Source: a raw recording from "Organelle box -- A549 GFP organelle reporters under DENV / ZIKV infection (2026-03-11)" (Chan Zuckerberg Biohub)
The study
Live human A549 lung adenocarcinoma cells, each well carrying one GFP-tagged organelle marker, were imaged in 3D every 6 h on a spinning-disk confocal: two uninfected wells, one with Dengue virus and one with Zika virus. Filming began a few hours after virus was added to the infected wells; the dose is not given.

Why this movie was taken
It is one field of uninfected control well B3, one of 17 control fields with this marker (wells A3 and B3), for comparison with Dengue (C3) and Zika (D3) fields. Left: GFP-tagged PNPLA2, a lipid-droplet marker, as a maximum projection that may not span the cells' whole depth; gamma 0.7, fixed contrast, brightest parts can saturate. Right: label-free phase of the same field, one plane. Scale 0.353 µm per pixel. Only four frames, at 0, 6, 12 and 18 h after the first, so cells can move, divide or detach unseen between them. No correction for bleaching, drift or focus was added. The field was not chosen for what it shows and may be uneventful.

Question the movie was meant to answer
Without virus, how do the PNPLA2-GFP signal and the cells' number, shape and position compare across 18 h, and what, if anything, changes?

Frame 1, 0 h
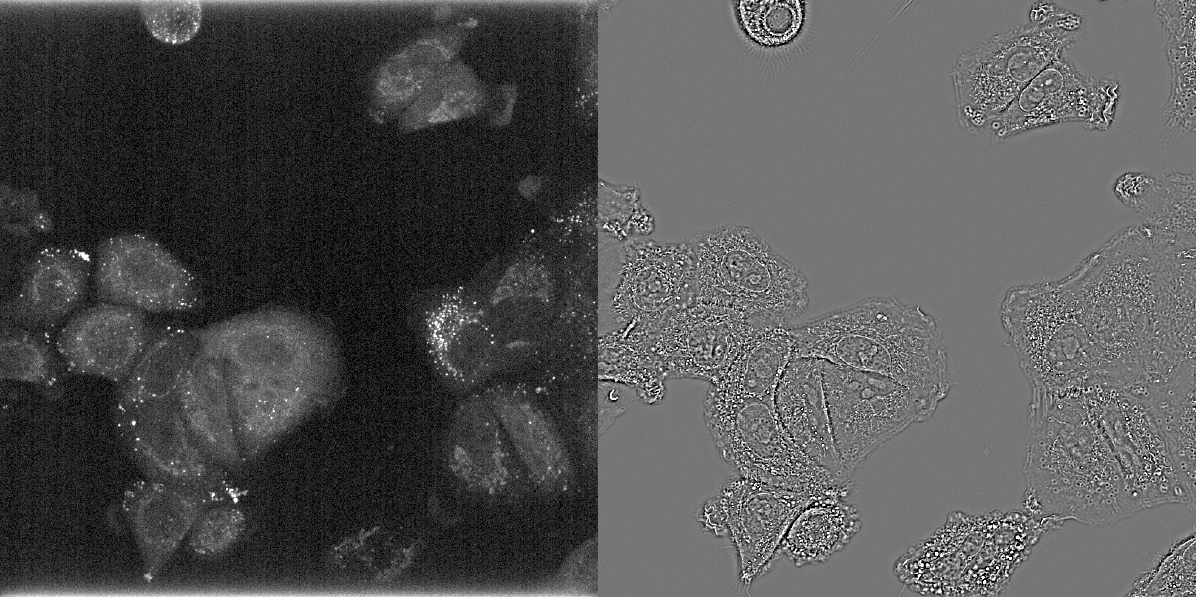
These A549 cells, from a human lung adenocarcinoma, store surplus fatty acids as triglyceride in lipid droplets, and PNPLA2 (ATGL) starts its release by cutting off the first fatty acid. In other work, the lipase moves from the ER to droplet surfaces [PMC3138737] and is tuned by the activator CGI-58 and the inhibitor G0S2 [PMC3198459]; freed fatty acids feed mitochondria and membranes. Dengue virus is known to draw on these stores [PMC3185800], so this uninfected well shows how much the lipase pattern varies without virus.

At the start, the cells sit in spread, subconfluent islands covering about half the field, with intact nuclei and nucleoli in phase; a separate pair of flat cells, one nucleus each, lies apart near the top. PNPLA2-GFP is mostly a dim haze through the cytoplasm, probably a cytosolic and ER pool, slightly stronger around some nuclei. Scattered puncta, many near cell margins, are probably lipase on small droplets, though a puncta count does not measure stored fat or lipolysis. Cells already differ: one in the right-hand group packs many bright puncta beside its nucleus, while a lower cell crammed with refractile bodies carries little marker. Bright clumps at some cell edges could be droplet clusters or autofluorescent material. One isolated cell at the field border is round and refractile. Its retraction fibres show that it was recently spread, but a smooth round body about 13 µm wide, probably an intact nucleus or else a vacuole, argues against metaphase. Early mitosis, re-spreading after division or detachment all remain possible.

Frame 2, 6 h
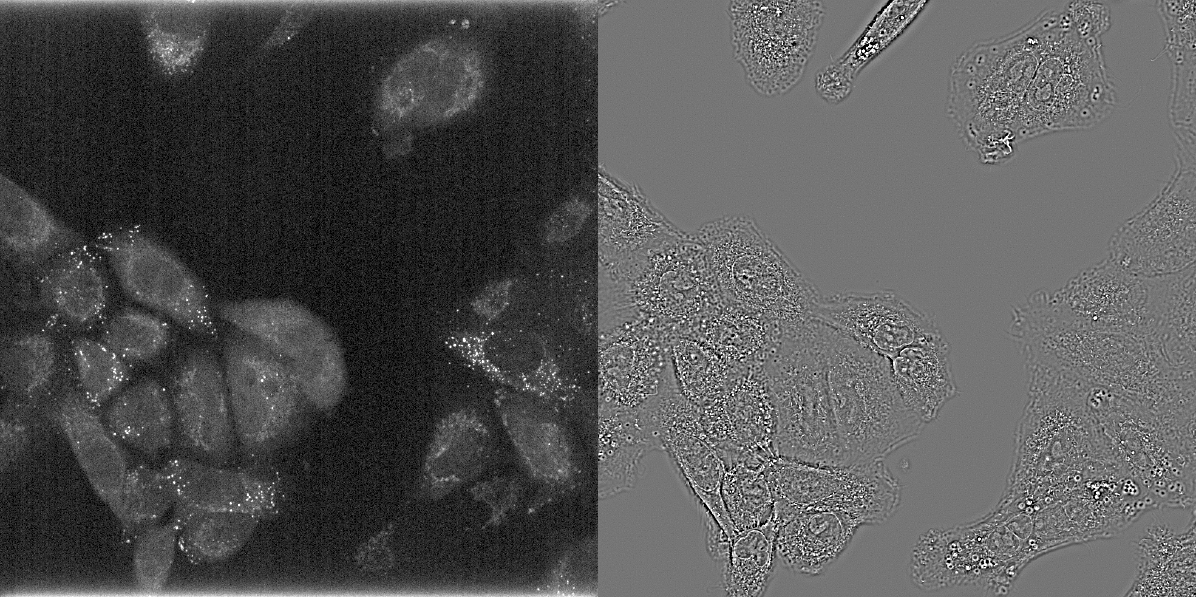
The uninfected cells remain attached, motile and apparently healthy, and they rearrange faster than 6 h sampling can follow. The left island now holds more, tighter-packed and often elongated cells, from division, immigration or both. Two small, closely apposed cells on its free side lie where one spread cell with a single nucleus sat, and both have its strong, even PNPLA2-GFP haze, so they could be recent daughters, but no division was caught. The lower cell packed with refractile bodies, earlier touching the right-hand group only by a thin process, now joins it broadly. At the top border, a spread cell lies where the rounded one was. It carries the same dense bright puncta, so the rounding was probably reversible, although replacement by a migrating cell is possible. Beside it a thin, elongated cell has entered the field, while the separate upper pair has only flattened and still shows two nuclei.

PNPLA2-GFP keeps its dim cytoplasmic pool, while puncta are redistributed. Former edge clumps are replaced by scattered dots at cell margins and poles, favouring mobile droplets over fixed debris, although identity is unproven. The right-hand cell's dense cluster gives way to a looser arrangement around a nucleus, plausibly through microtubule transport and cell reshaping. Refractile bodies in the lower right-hand cells carry little PNPLA2-GFP, so they may be vacuoles or lipase-poor droplets.

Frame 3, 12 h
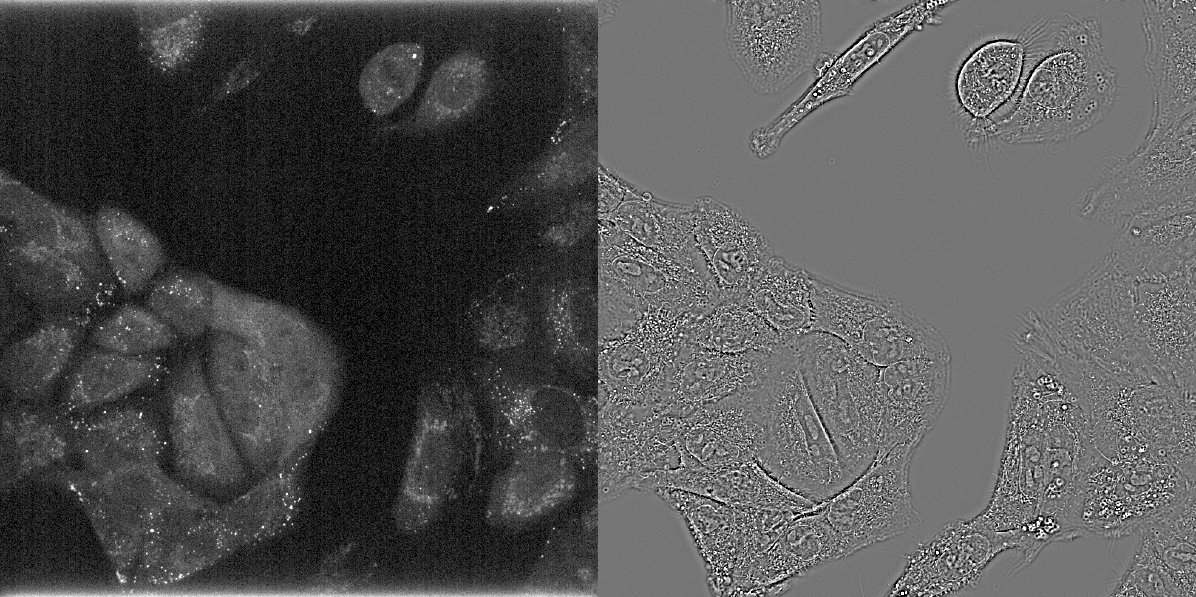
The uninfected cells keep spreading and repacking, and now cover about 65% of the field, up from 59% at 6 h. In the left island, the narrow lower cells have flattened into a broad sheet, and the two apposed cells on the free side now lie flat within a smooth outer margin. This fits daughters re-spreading after mitosis, but does not prove it. The smooth edge probably reflects contractile actin shared across joined cells. The thin cell at the top has migrated farther in, its front end advancing about 30 µm and its nucleus now in view. The right-hand group has reshaped, leaving fine fibres at one edge.

One cell of the separate upper pair, flat with a clear nucleus at 0 and 6 h, is now compact and refractile with radiating retraction fibres. Its nuclear outline is no longer visible, while its flatter partner keeps a round nucleus. It has probably rounded up for mitosis, although chromosomes are not labelled.

PNPLA2-GFP keeps its cytoplasmic pool without obvious brightening. The brightest puncta fall from about 8 to 6 per 1000 µm² of cell while the total of detectable dots barely changes, so lipase is spread over dimmer dots or some dots are leaving focus. Many dots still line margins, but a loose cluster persists beside one large right-hand nucleus. A neighbouring cell crowded with refractile bodies carries only moderate marker.

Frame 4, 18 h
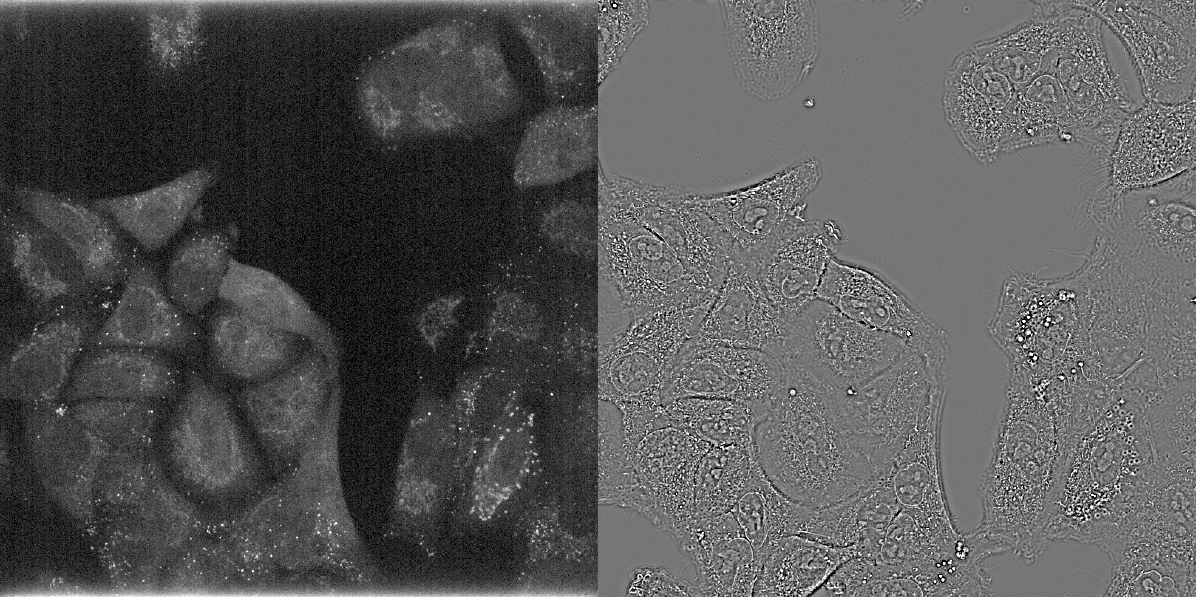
The uninfected cells remain mostly attached and appear to be gaining numbers, still without a caught division; they now cover about 73% of the field. Where the compact refractile cell and its flat partner sat, a cohesive group now shows about four nuclei, so rounding there probably was mitotic. One division gives three, so the partner divided too or a cell joined from the nearby edge. At that edge another cell, spread earlier, is now compact with retraction fibres and may be the next to divide. The thin migrating cell has gone, having left the field or detached. In the left island, cells interlock more tightly, and the lower end has advanced some 20–30 µm so that thin lamellae meet those of the right-hand group. The lower part of its free margin is now a long, shallow concave arc. In MDCK colonies concave edges assemble contractile actin cables [PMC10482382], and similar tension could act here.

PNPLA2-GFP keeps its cytoplasmic pool, and many island cells show fewer bright dots and more perinuclear haze, possibly lipase returning to ER. One right-hand cell does the opposite: bright puncta match the refractile bodies around its nucleus. It is probably the body-rich cell that was only moderately marked at 12 h, so lipase may have been recruited to existing droplets. Similar bodies in the cell above carry little marker, supporting a mixed population. Across 18 h, the brightest puncta fell from about 9 to 5 per 1000 µm² of cell, while total dots and haze did not fall, a drift to allow for when judging infected wells.

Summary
A549 cells store fatty acids as triglyceride in lipid droplets. PNPLA2 (ATGL) starts their release, and in other work it moves between ER and droplet surfaces [PMC3138737]. Here most PNPLA2-GFP formed a cytoplasmic haze, with puncta that varied from cell to cell.

At 0 h the cells sat in subconfluent islands, and one right-hand cell held a dense cluster of puncta. By 6 h the left island had tightened, that cluster had loosened, and a round cell at the top border had been replaced by a spread one, probably the same cell. By 12 h the island's lower cells had flattened into a sheet, and one cell of the separate upper pair was compact, with no visible nuclear outline. By 18 h that pair's site held about four nuclei, a cell nearby had become compact, lamellae joined the island's lower end to the right-hand group, and another right-hand cell carried bright perinuclear puncta. A thin cell crossed the top at 6 and 12 h and was gone by 18 h.

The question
This movie answers it partly. Without virus, PNPLA2-GFP kept its dim pool in all four frames. Detectable puncta stayed near 28 per 1000 µm² of cell, but the brightest fell from about 9 to 5, a decline also seen in both A3 control fields checked but hardly in another B3 field. Individual cells changed more: the right-hand cluster loosened, and one cell gained bright puncta at 18 h.

Most cells stayed attached, moved and reshaped, and cell cover rose steadily from 51% to 73% of the field. Nuclei that could be made out rose from roughly 20 to 35, but 6 h gaps and open borders prevent separating division from immigration. Steady haze and dot width argue against bleaching or defocus as the sole cause of the puncta decline, but cannot exclude them. One field cannot define the control range.

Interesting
First, refractile bodies differ in PNPLA2: at 18 h one right-hand cell has marked bodies, while a cell above has marker-poor ones, as did lower cells at 6 h. The marked cell is probably one whose bodies were only moderately marked at 12 h, so marking may change within hours. The poor ones could be protected droplets, or vacuoles or lamellar-body-like organelles. The contrast is fairly sure, although phase is one plane; identity is unknown. Co-stain for neutral lipid, PLIN2 and LAMP1, and film every few minutes.

Second, cells on the left island's free edge keep a strong, even haze in all four frames, mostly above their neighbours, with few bright puncta from 6 h on. This could reflect an inherited higher expression, thicker cells or lipase kept off droplets. The pattern is fairly sure, its cause is not. Measure GFP per volume, then feed oleate and watch recruitment.

Third, the lower part of the island's free edge advances by 18 h into a smooth, shallow concave arc, plausibly under a shared actomyosin cable as at concave edges of MDCK colonies [PMC10482382]. The shape is clear, the mechanism a guess. Image F-actin and phospho-myosin, and test recoil after laser cutting.

